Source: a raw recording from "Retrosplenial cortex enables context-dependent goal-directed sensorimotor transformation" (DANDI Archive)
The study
Thirsty head-fixed mice learn to lick for water within 1 s of a 3 ms whisker deflection, but only during one of two background noises, which alternate every 20 trials; licking after a 10 ms tone is always rewarded. The authors ask how context changes cortical activity between sensation and movement.

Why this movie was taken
It is one of many sessions, not chosen for its content. Awake mouse RD055 (female), left dorsal cortex through the cleared skull, widefield; single cells are not resolved. GCaMP6f in layer 2/3 excitatory neurons (line inferred): brighter means more population calcium, but blood volume and movement also alter brightness (no haemodynamic correction here). One dF/F panel, -1.3% (black) to +5.1% (white), each pixel's 25th percentile subtracted. Anterior right, lateral up, midline at bottom; top right corner is outside the brain. 200 frames, 0.15 s each (15 raw frames averaged), 0-29.85 s; pixels 27.8 µm, enlarged 2x. Pink noise (whisker rewarded): 2.9 s whisker, first lick ~3.6 s, water; 12.7 s tone, first lick ~13.1 s, water; 21.6 s no-stimulus trial, no lick response. Other movements unlisted. Approximate atlas positions (x from left, y from top, %): whisker S1 (36,42), whisker S2 (34,26), auditory (26,18), tongue/jaw S1 (61,41), tongue/jaw M1 (74,52), anterolateral motor (80,66), whisker M1/M2 (70,81), retrosplenial (43,90).

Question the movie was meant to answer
Does brightness change around the whisker, tone and no-stimulus trials, or at other times, and where and when?

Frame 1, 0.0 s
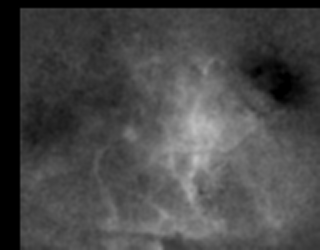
Excitatory neurons of layer 2/3 across the left dorsal cortex are being watched as populations. Spiking lets calcium into these cells and GCaMP6f brightens, so each area's brightness follows its pooled activity, mixed here with uncorrected blood volume and movement. In mice, a whisker deflection is known to reach whisker S1 and S2 by way of the thalamus within tens of milliseconds, then whisker motor cortex; tones recruit auditory cortex. Tongue/jaw sensorimotor and anterolateral motor areas become engaged around licking. Pink noise makes the whisker rewarded in this block, so the session probes how a brief touch becomes a lick.

No listed stimulus has come yet, but the cortex is not silent. Activity is raised in a broad patch around and just medial to tongue/jaw S1, at about 2% above each pixel's low baseline, while whisker S1, whisker S2 and auditory cortex sit near theirs. Orofacial or forelimb movements could probably drive this pattern, though behaviour is not shown. Bright branching lines running toward the midline follow surface vessels, so blood or brain motion contributes to the signal. The dark spot at the anterolateral margin is unlikely to be silenced neurons: in a calcium-insensitive GFP mouse doing this task, a spot in a similar place darkens just before each trial's first lick, so an unlisted lick or jaw movement is possible here.

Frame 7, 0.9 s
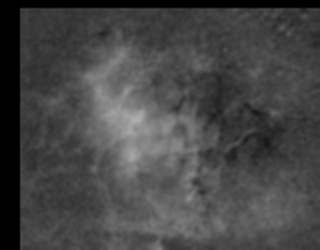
Without any listed stimulus, whisker cortex has become active. Over the first half second the populations around tongue/jaw S1 quieten, while the veins and tissue along the midline brighten, peaking at about 0.5 s before fading. The signal follows vein paths, so blood or brain motion probably produces much of it rather than firing next to retrosplenial cortex. From about 0.6 s activity builds in and medial to whisker S1 and laterally toward S2. By 0.9 s a continuous band spans whisker S1 and S2, while tongue/jaw S1 and M1 drop to a low level.

The whisker deflection is still 2 s away, so this is not the trained touch response. The mouse has probably begun whisking or another movement, which is known to drive barrel cortex through reafferent input; an internally generated cortical wave is the alternative. Vessel edges in relief and new texture at the anterolateral corner suggest brain motion, favouring movement.

The dark anterolateral spot vanishes within about 0.3 s, as the midline veins fade and tongue/jaw S1 falls quiet. A bout of licking or jaw movement ending here would fit all three. A surface vessel between whisker S1 and tongue/jaw S1 has also begun to darken since 0.6 s, possibly dilating after the tongue/jaw activity.

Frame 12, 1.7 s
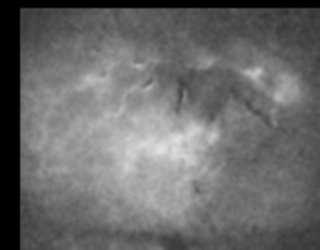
Much of the dorsal cortex becomes active together, still 1.2 s before the whisker deflection. Until 1.5 s, activity in whisker S1 persists and its peak drifts medially, while tongue/jaw S1 and M1 stay low and the vessel between them and whisker S1 stays dark, so some dilation has preceded what follows. Then, within a single 0.15 s step, the signal rises almost everywhere, by a median of about 1.3%. The step is largest medial to tongue/jaw S1, and the highest level is reached medial to whisker S1, probably in limb somatosensory cortex. Tongue/jaw S1 jumps more than whisker S1, though from a lower start; only the midline strip gains little, so this is not a uniform change in light.

A patch this focused, off the vessels, suits GCaMP6f reporting synchronous spiking. Speed alone does not prove it, because calcium-insensitive GFP also brightens by about 1% as mice start to run (PMC12119086). A body movement or a jump in arousal probably drives it, since both are known to engage wide areas of cortex. Lateral vessels gain light and dark edges in the same step, supporting movement but also contaminating the signal there.

A patch at the anterolateral margin, where the dark spot had been, brightens from 1.1 s, peaks near 1.2 s and persists. The GFP mouse shows such a patch too, bright between licks, so it need not be neuronal.

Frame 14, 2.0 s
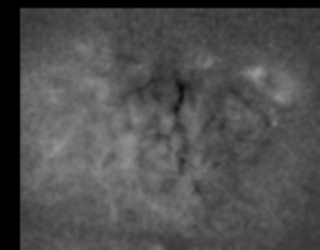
The burst of shared activity is ending almost as quickly as it began. The populations medial to whisker S1 and tongue/jaw S1, which were strongest, start to dim by 1.8 s, and by 2.0 s most of the dorsal cortex has lost much of its signal. Posterior cortex and a small area medial to whisker S1 stay modestly raised. A fall this fast fits calcium clearing once synchronous firing stops, because GCaMP6f decays over a few tenths of a second, so the underlying spiking was probably brief.

Blood probably contributes too. The branching vessel between whisker S1 and tongue/jaw S1, already dark before the burst, darkens further along its length, while the paired light and dark edges seen at 1.7 s fade. Dilation in response to the earlier activity would absorb more light and exaggerate the loss, although residual brain motion could also darken vessels.

The anterolateral patch dims but outlasts the burst, so it is at least partly separate from it. The whisker deflection is still 0.9 s away.

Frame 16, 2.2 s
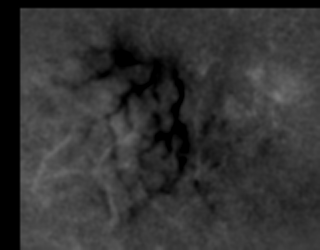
The surface arteries are probably dilating as the cortex beneath them quietens. The vessel between whisker S1 and tongue/jaw S1 leads, then branches reaching back over whisker S1 and a trunk near S2 join it. By 2.2 s they form a connected tree that looks wider, partly because its darkest parts reach the display floor. The lateral trunk and medial branching suit middle cerebral artery branches. Blood absorbs excitation light and GFP emission, so the dark tree near S1 and S2 does not mean neurons there are silenced.

The darkening grows over three frames without paired light edges, so dilation now looks likelier than the residual motion I left open at 2.0 s. The leading vessel had been dark since about 1 s, so its dilation began before the burst, probably in response to the earlier tongue/jaw or whisker-cortex activity, or to arousal. The rest of the tree follows the burst by about 0.3 s, which fits early neurovascular coupling but could equally continue that first response. Posterior lines running toward the midline stay lighter; they may be veins, which dilate less.

Between vessels, activity keeps falling, with a small remnant medial to whisker S1. The anterolateral patch fades too.

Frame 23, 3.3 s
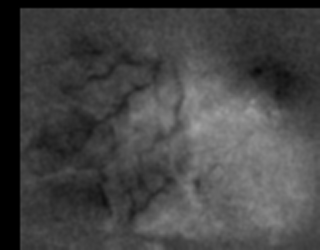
The touch-to-lick sequence is now under way, with frontal cortex rising before the first detected lick. Until about 2.9 s darkness spreads from the arteries into the tissue medial to whisker S1 and over posterior cortex. This supports dilation, with capillary blood volume probably following the earlier burst, although reduced firing could add to it.

The whisker is deflected at 2.9 s. By 3.0 s the dark pool has begun to shrink, and by 3.1 s the populations just anteromedial to whisker S1 are brighter than their surroundings, as a thalamic touch input would allow. The vascular recovery underneath prevents isolating the size or onset of that response. Tongue/jaw S1 and M1, anterolateral motor and whisker motor cortex rise in the same step, each by 0.8 to 1%, and strengthen by 3.3 s, so no order between touch and frontal areas can be resolved. Auditory and posterior cortex stay low. The frontal lead of about 0.3 to 0.5 s over the lick at ~3.6 s could reflect lick preparation, or whisking and jaw movement already begun. The anterolateral dark spot returns 0.3 s before the lick, the same lead seen in the GFP mouse, favouring orofacial movement already under way.

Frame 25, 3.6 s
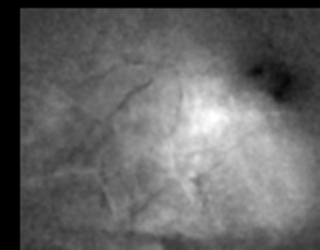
The cortex passes from touch toward licking, as tongue/jaw S1 becomes its most active area. Its populations pull ahead at 3.5 s and come close to the top of the display range by 3.6 s, with the peak just anteromedial to the marked centre. Tongue/jaw M1 gains somewhat less from 3.3 s, about 1.6% against 2.1%, while anterolateral motor, whisker motor and whisker S1 each gain about 1.1 to 1.3%. The rise is therefore broad, with an added peak in and medial to tongue/jaw S1, rather than a shift away from whisker cortex.

Such a strong sensory response probably reflects feedback from jaw and tongue movement. The rise precedes the detected lick, but the jaw can open and the tongue extend before the spout registers contact; motor input to S1 is another possibility. In the GFP mouse tongue/jaw cortex darkens as licking starts, so blood or movement alone is unlikely to make it brighten here. Water probably comes too late to start this rise.

The dark arterial tree fades over both steps, fitting vessels returning toward resting width, so clearing blood probably adds to the brightening of whisker and posterior cortex. The anterolateral dark spot persists as tongue/jaw activity grows.

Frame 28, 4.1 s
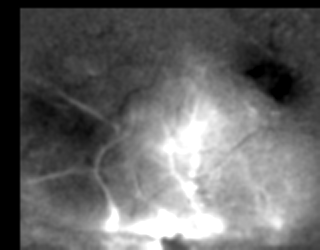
Venous blood probably drains or is squeezed from the surface veins as the mouse licks, on top of continuing tongue/jaw activity. Tongue/jaw S1 holds its response, slightly weaker, at 3.8 s. By 3.9 s the veins running toward the midline and the tissue along the sinus brighten sharply, many reaching the display ceiling, and they stay bright at 4.1 s. Neurons would not trace vessel paths like this, whereas less absorbing blood would; a pressure change from body bracing or breathing, or brain motion, could cause it. Midline vessels also brighten shortly after the first lick in the calcium-insensitive GFP mouse, and calcium-independent midline signals are reported in tdTomato mice in a related whisker task (PMC8285666), so this part is not calcium. The shared behaviour of these lines supports my earlier guess that they are veins.

The brightest cortex moves medially at 3.9 s, to a patch just medial to tongue/jaw S1 that gains over 1%, then shrinks. Sensory feedback from licking and water is likely, but overlying veins inflate the signal. Tongue/jaw S1 itself, tongue/jaw M1 and anterolateral motor cortex each gain only about 0.4 to 0.6%. Cortex posterior to whisker S1 darkens, more likely from blood or reduced activity than from touch. The anterolateral dark spot deepens with licking, again fitting facial movement.

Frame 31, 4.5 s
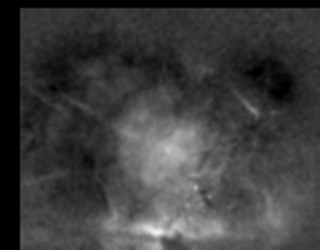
Activity retreats from tongue/jaw and frontal cortex into a broad area medial and posterior to tongue/jaw S1, probably limb somatosensory cortex. Tongue/jaw S1 drops sharply by 4.2 s, while the midline veins and sinus are still near the display ceiling, so its fall is not simply a venous effect. Weaker orofacial feedback is likely, although ongoing licking cannot be excluded. Tongue/jaw M1 and anterolateral motor cortex also subside by 4.5 s.

The venous brightening then collapses, after about half a second. Such a quick reversal favours a transient pressure change or brain motion over slow drainage; small paired light and dark edges near the midline support some motion. The limb-area patch remains without following the vessels, so persistent neuronal activity from forelimb or postural movement is plausible.

Cortex lateral to whisker S1, around S2, darkens in an arc from 4.2 s. Renewed dilation after the touch and licking probably contributes, but reduced firing is possible. The anterolateral dark spot weakens alongside tongue/jaw activity, again consistent with facial movement.

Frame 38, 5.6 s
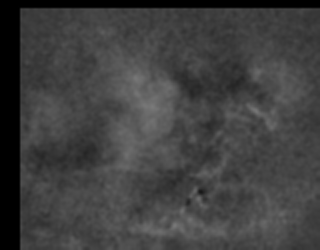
The high activity around the reward is winding down toward the pre-trial level. In the probable limb area medial to whisker S1, the population signal falls by 4.8 s, recovers briefly at 5.1 s and then fades. The midline veins and sinus brighten a second time, peaking at about 5.0 s, one step before the limb rebound. The anterolateral spot deepens with them, so a further lick or jaw movement is possible, with a small limb movement following. What remains by 5.6 s is a faint band from near S2 to just anteromedial to whisker S1. Weak whisker-related firing could explain it, but the dark arc there lifts over the same second, so returning blood volume probably contributes.

Cortex in and just lateral to tongue/jaw S1 darkens from 4.7 s, about a second after that area's peak, then lightens by 5.6 s. Delayed arterial dilation fits this timing, although reduced firing is possible.

The anterolateral dark spot stays strong until 5.1 s, then gives way to a slightly bright patch. It therefore outlasts visible tongue/jaw S1 activity, weakening my suggestion that they subside together; continued facial movement remains possible.

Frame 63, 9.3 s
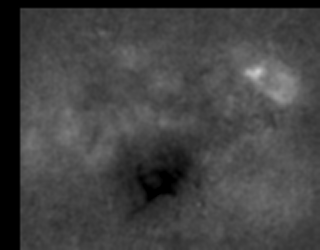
No stimulus falls in this interval, yet two cortical areas become active in turn. After a darkening that crosses whisker S1, S2 and posterolateral cortex, deepest between about 6.4 and 6.9 s, whisker S1 and posterior cortex rise together from 7.2 s, by 1 to 2%, and fade by 7.8 s. Blood following the weak activity there at 5.6 s is plausible for the darkening; whisking or an internal state could drive the rise.

The probable limb somatosensory area medial to whisker S1 and tongue/jaw S1 then passes through its own cycle. Its populations rise from 7.8 s, surge again to a peak near 4% at about 8.6 s and halve in the next step; by 9.3 s the same area has dropped to the display floor. A forelimb, hindlimb or postural movement could probably drive the firing. No venous brightening accompanies it. Local blood volume then likely rises as arterioles dilate, since loss of calcium signal alone would hardly push the area so far below its surroundings; suppressed firing may add to it.

The anterolateral patch stays bright within a fixed outline and strengthens until 8.7 s. The GFP mouse shows a similar bright patch between licks, so it probably reports a facial or optical change in one structure, rather than neuronal firing.

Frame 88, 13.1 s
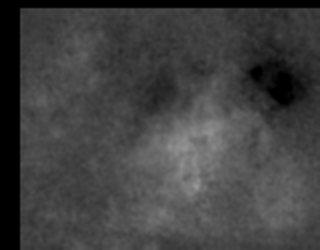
The tone trial has reached its first detected lick, and cortex just medial to tongue/jaw S1 is now the most active region. Its population signal is higher than at 12.4 s and extends toward the probable limb area, with a weaker rise in frontal cortex. Tongue/jaw S1 itself reaches only about 0.8%, less than the 1.8% it showed before the tone. Lick preparation, jaw feedback and body movement could all contribute. Auditory cortex gains only about 0.3% after the tone, within the range of its earlier swings, so no tone response stands out.

Before the tone, the dark medial pool lasts through 9.9 s, then gives way by 10.5 s to activity on its anterolateral side; blood clearance and a new limb movement probably overlap. At 12.4 s a band runs from lateral whisker cortex to tongue/jaw S1, so the orofacial network was already active before the tone. It fades by 12.8 s, and a dark pool forms medial to whisker S1 by 12.6 s, again fitting blood filling or reduced firing. The tone-trial rise therefore starts from an already changing baseline.

The anterolateral patch brightens and dims repeatedly, then turns dark one to two frames before the lick. This again favours a link to facial movement.

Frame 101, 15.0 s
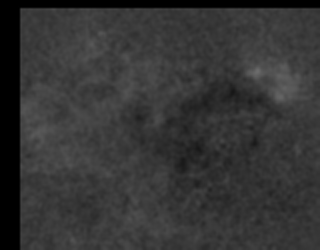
The tone-trial lick passes through the same stages as the whisker trial but much more weakly, then whisker cortex takes over. Activity medial to tongue/jaw S1 peaks at 13.3 to 13.5 s, 0.2 to 0.4 s after the detected lick, probably from jaw and tongue feedback plus body movement. Tongue/jaw S1 itself reaches only about 1%, roughly a quarter of its level in the whisker trial, so one licking response does not fix the size of the cortical one. The midline tissue and veins brighten from 13.3 s, peak at 13.5 s and have lost most of that gain by 13.8 s. This repeats the timing seen after the first reward, so the venous signal probably follows a pressure change or brain motion tied to licking, whichever stimulus prompted it.

As tongue/jaw and frontal cortex dim, the populations in whisker S1 become active, clearest at 14.4 to 14.7 s, and quieten by 15.0 s. No whisker deflection is listed, so self-generated whisking is likely.

Tongue/jaw S1 and the cortex anterolateral to it darken below their surroundings from about 13.9 s, just over half a second after the peak, again fitting delayed dilation, although reduced firing may add. The anterolateral spot turns bright by 14.7 s, once tongue/jaw activity has ended.

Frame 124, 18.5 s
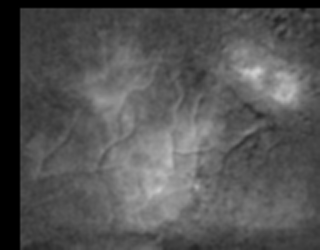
The mouse appears to move abruptly at the end of a spell of patchy spontaneous activity, about 3 s before the no-stimulus trial. Posterior populations, probably visual cortex, are active at 15.6 s and strengthen by 15.9 s together with whisker S1 and a small limb-area focus. They fade by 16.2 s. Tongue/jaw S1 then rises on its own to almost 2% at 16.5 s, without the venous brightening or dark anterolateral spot that came with licking, and is still raised at 16.8 s with the posterior area and lateral whisker cortex.

By 17.2 s most of the cortex has dimmed, and it darkens further by 17.9 s along branching paths around whisker S1 and the limb area. Rising blood volume probably adds to reduced firing.

From 18.3 s the cortex brightens again, and by 18.5 s activity spans whisker S1/S2 and, most strongly, the probable limb and trunk area, with less in frontal cortex. Relief along vessels shows brain motion, so movement probably both drives and contaminates this rise.

The anterolateral patch stays bright while cortex dims, and is bright with tongue/jaw S1 active at 16.5 s. This weakens the link I drew between its dark state and tongue/jaw activity.

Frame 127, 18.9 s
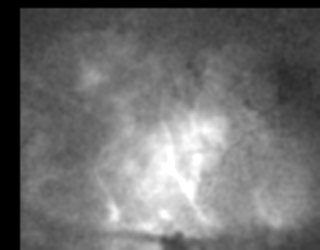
A strong burst of activity sweeps the probable limb somatosensory cortex, most likely driven by a forelimb, hindlimb or postural movement. These populations gain further at 18.6 s, then reach the display ceiling by 18.8 s in a diagonal band ending just medial to tongue/jaw S1. The vessel relief has largely gone by then and the band ignores vessel paths, so neuronal firing explains this rise better than brain motion. Whisker S1 and S2 meanwhile stay raised at about 2%, with a small bright focus posterior to S2.

At 18.9 s veins and midline tissue brighten in one step, after the limb-area surge, and tongue/jaw S1 and M1, anterolateral motor and medial frontal cortex near whisker M1/M2 each rise by about 0.7 to 0.9%. Veins did this after both rewarded licks, but no lick or water is listed here; the pressure change or motion probably accompanies vigorous movement generally, though an unlisted lick is possible.

The anterolateral patch dims at 18.8 s and falls below its surroundings at 18.9 s, without reaching the depth seen around the rewarded licks. It again coincides with venous brightening, so both may follow the same orofacial or body movement.

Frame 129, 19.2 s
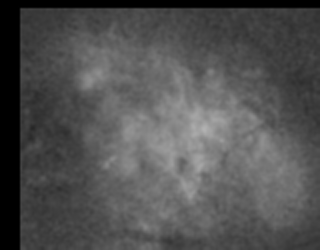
The limb-area burst is collapsing within about 0.3 s, so the firing behind it was probably brief. The veins and midline tissue lose most of their brightness by 19.1 s, whereas the limb populations lose as much or more in the following step, down to about 2% by 19.2 s. The neuronal decline therefore continues after the venous change and fits GCaMP6f decay, although the vessels exaggerate its first part. This venous episode is even shorter than the half second after the first reward, again favouring transient pressure or brain motion over slow drainage.

Tongue/jaw M1 and anterolateral motor cortex fade much less, so they now stand almost level with the limb area; continuing motor activity is plausible. Medial frontal cortex near whisker M1/M2 falls by about half. The small focus posterior to S2 also persists, suggesting a source separate from the burst.

A small dark spot deepens inside the limb area, possibly early arteriolar dilation, while posterior cortex darkens more diffusely from blood or reduced firing. The anterolateral dark patch becomes less distinct as the venous signal subsides, consistent with its possible link to movement.

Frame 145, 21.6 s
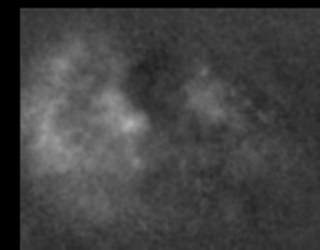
The no-stimulus trial arrives with whisker and posterior cortex already active, so the trial did not start this pattern. A focus just medial to whisker S1 lights up by 20.7 s, then activity spans whisker S1 and posterior, probably visual, cortex by 21.1 s and persists at 21.6 s. Self-generated whisking or an internally generated cortical state could drive it. Tongue/jaw S1 is only modestly raised and frontal motor cortex has quietened, consistent with no lick response.

Earlier, a second broad rise comes at 19.5 s, lifting whisker S1 and S2, auditory, limb and midline cortex together. It is strongest between auditory cortex and S2, near 3% at 19.6 s, without a listed tone, and is fading by 20.0 s. Another movement with its noise and whisker input, or spontaneous activity, is possible. Tongue/jaw and anterolateral motor areas stay raised until about 20.4 s, outlasting the limb area.

The small dark spot in the limb area grows into a branching vessel by 20.0 s, and surrounding tissue darkens by 20.4 s before recovering. This strengthens the case for arteriolar dilation after the burst. A new dark pool anterolateral to whisker S1 probably includes similar blood changes. The anterolateral patch turns bright at 19.5 to 20.0 s, after the venous episode, then disappears.

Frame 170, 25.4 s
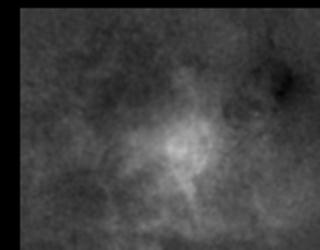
Whisker S1 surges just after the no-stimulus trial begins, although no whisker is deflected. Its population signal, already about 2% at 21.6 s, doubles to 4% by 21.9 s in a focus in and just medial to the marked centre, the strongest whisker-cortex activity so far, then declines through 22.2 s. It was active before the trial, so whisking or an internal state is likelier than a response, but one trial cannot exclude a reaction to trial onset. Tongue/jaw S1 falls over the same frames and frontal cortex stays low, consistent with no lick response. Small foci join in the probable limb area. By 22.8 s most of this has faded, leaving a weaker band near retrosplenial cortex.

Whisker S1 then drops close to the display floor by 23.4 s, with dark vessel lines running medially, and a dark pool persists medial to it at 24.1 s. Delayed dilation fits, though reduced firing may add. Auditory cortex rises modestly at 24.6 s without a listed tone.

From 25.2 s the limb area medial to tongue/jaw S1 becomes strongly active, probably with a new body movement; a bright vein-like line nearby suggests some vascular contribution. The anterolateral patch, bright from about 23 to 25 s, turns dark in the same step. It darkens before first licks in the GFP mouse, so an unlisted lick or jaw movement is possible.

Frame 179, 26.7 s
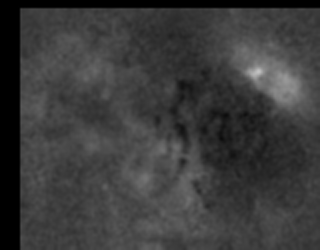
The limb-area burst peaks and gives way to blood-related darkening. Activity medial to tongue/jaw S1 strengthens at 25.5 s, and the veins and midline tissue brighten with it, peaking at about 25.9 s. Such venous episodes have now come around both rewarded licks and three times without a listed lick, here, near 0.5 s and at 18.9 s. Each came with a dark or darkening anterolateral spot, whereas the limb burst near 8.6 s had neither. Vigorous movement remains a possible common cause, but unlisted licking or jaw movement fits at least as well. The venous brightness is largely gone by 26.3 s, whereas the limb populations, strongest now on their posteromedial side, stay raised until 26.6 s, so neuronal firing outlasts the venous change.

From 26.3 s darkness spreads across tongue/jaw M1 toward anterolateral motor cortex, and by 26.7 s a branching vessel between whisker S1 and tongue/jaw S1 is dark. Arterial dilation fits the vessel; in motor cortex, which was only modestly active, reduced firing may contribute too.

The anterolateral patch is darkest near 25.8 s and turns bright by 26.4 s, behind a straight medial border. This probably marks the brain's edge, suggesting tissue outside cortex shifted by movement.

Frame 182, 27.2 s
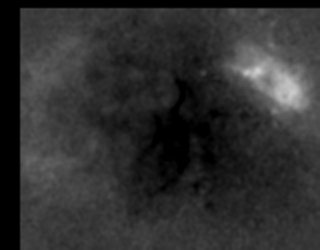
Blood is probably filling the cortex that was just active, as functional hyperaemia follows the limb-area burst. The artery between whisker S1 and tongue/jaw S1 is already dark at 26.7 s. By 26.9 s its segments widen and darkness deepens just medial to tongue/jaw S1. By 27.0 s vessel and tissue merge into one pool at the display floor, and by 27.2 s the pool has extended posteromedially into the limb area, with a dark branch leading toward the midline. Cortex nearer tongue/jaw M1 lightens slightly in that last step.

The limb populations' remaining calcium signal vanishes within 0.5 s. GCaMP6f decay would return it toward baseline, but sinking below posterior cortex needs absorbing blood, reduced firing or both. The darkening arrives over a second after the burst began, and the posteromedial side, active longest, darkens last, which suits dilation tracking local activity.

The anterolateral patch dims slightly at 27.0 s, then brightens further while cortex darkens, so it still behaves as separate from cortex.

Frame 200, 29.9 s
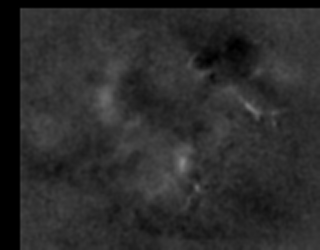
Blood is probably clearing from the limb area as its arteries narrow after the burst, ending a hyperaemic phase of about 1.5 s. The pool is smaller by 27.6 s, lateral side first, and nearly gone by 28.1 s. Recovery without a limb surge fits vascular clearance, although returning baseline firing may add.

Whisker cortex then becomes active without a listed deflection. A broad lateral rise at 28.1 s concentrates in whisker S1 by 28.5 s and fades by 28.9 s. Whisker S1 brightens again at 29.6 s, about 1%, leaving a narrow focus within it at 29.9 s. Spontaneous whisking or an internal state could drive both. A small elongated bright feature in the limb area strengthens from 28.2 s. It keeps the position and shape it had before the tone, so it may mark a vessel rather than a neuronal focus; a faint rise in the tissue beside it could be firing. Tongue/jaw and frontal cortex show no lick-like surge.

The anterolateral patch loses its brightness by 27.6 s and stays neutral. The dark spot that deepens by 29.9 s lies posterolateral to it, so it is a different structure and does not test the patch's link to movement. Sharpening vessel edges nearby suggest a slow local shift.

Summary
Layer 2/3 excitatory populations across dorsal cortex brighten through GCaMP6f when they fire, and blood and movement are layered on that signal. The cortex was rarely quiet. Whisker cortex was active at 0.9 s and a broad burst followed at 1.7 s, both before any listed stimulus. After the 2.9 s deflection, activity rose near whisker S1 and in frontal and tongue/jaw cortex together by 3.1 s. It peaked in and medial to tongue/jaw S1 from the 3.6 s lick to 3.9 s, probably through orofacial feedback, then subsided by about 5.6 s. The tone-trial lick at 13.1 s came with a weaker rise medial to tongue/jaw S1, strongest at 13.3 to 13.5 s; tongue/jaw S1 itself reached about 1%, against 4% in the whisker trial. Probable limb cortex surged near 8.6, 18.8 and 25.2-25.8 s without a listed stimulus, probably with body movements. Whisker S1 reached its highest level, 4%, at 21.9 s, with no deflection. Darkening followed several bursts (2.0-2.9, 9.3, 20.0-20.4, 26.7-27.2 s), often along branching vessels, fitting arterial dilation and added blood volume.

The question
Partly answered. Brightness rose around both rewarded trials: near whisker S1, tongue/jaw and frontal cortex from 3.1 s, then most in tongue/jaw S1 at 3.6 s; and medial to tongue/jaw S1 at 13.1-13.5 s, with no auditory rise beyond its usual swings. At 21.6 s whisker and posterior cortex were already active, whisker S1 then doubled by 21.9 s, and no lick-like frontal surge followed. Changes at other times were as large (1.7, 18.8, 25.5 s). With one trial of each type, no movement record and no blood correction, the movie cannot isolate sensory responses, or separate lick preparation from movement. All trials shared pink noise, so it says nothing about context.

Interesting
1. Midline veins brightened at about 0.5, 3.9-5.1, 13.3-13.7, 18.9 and 25.5-26.1 s, each time with a dark or darkening spot at the anterolateral margin; three episodes had no listed lick. In a calcium-insensitive GFP mouse a similar spot darkens about 0.3 s before first licks and midline vessels brighten just after, so neither needs calcium. Unlisted licking or jaw movement is likely, vigorous body movement possible. Face video, continuous lick records and isosbestic imaging would test this.

2. Darkening often followed local activity within about 0.3 to over 1 s, but the vessel between whisker S1 and tongue/jaw S1 was dark by 1 s, before the 1.7 s burst. At 27.0-27.2 s darkness reached the longest-active limb area last. Local neurovascular coupling is likely, with reduced firing possibly contributing. Reflectance imaging at two wavelengths, plus two-photon measurement of arteriole diameter, would separate them.

3. Whisker cortex became active without a listed deflection at 0.9, 7.4, 14.4-14.7, 21.1-22.2 and 28.5 s. Self-generated whisking is plausible, an internal state equally open. Whisker video aligned to haemodynamically corrected calcium, and whisker trimming or infraorbital nerve block to remove reafference, would distinguish them.

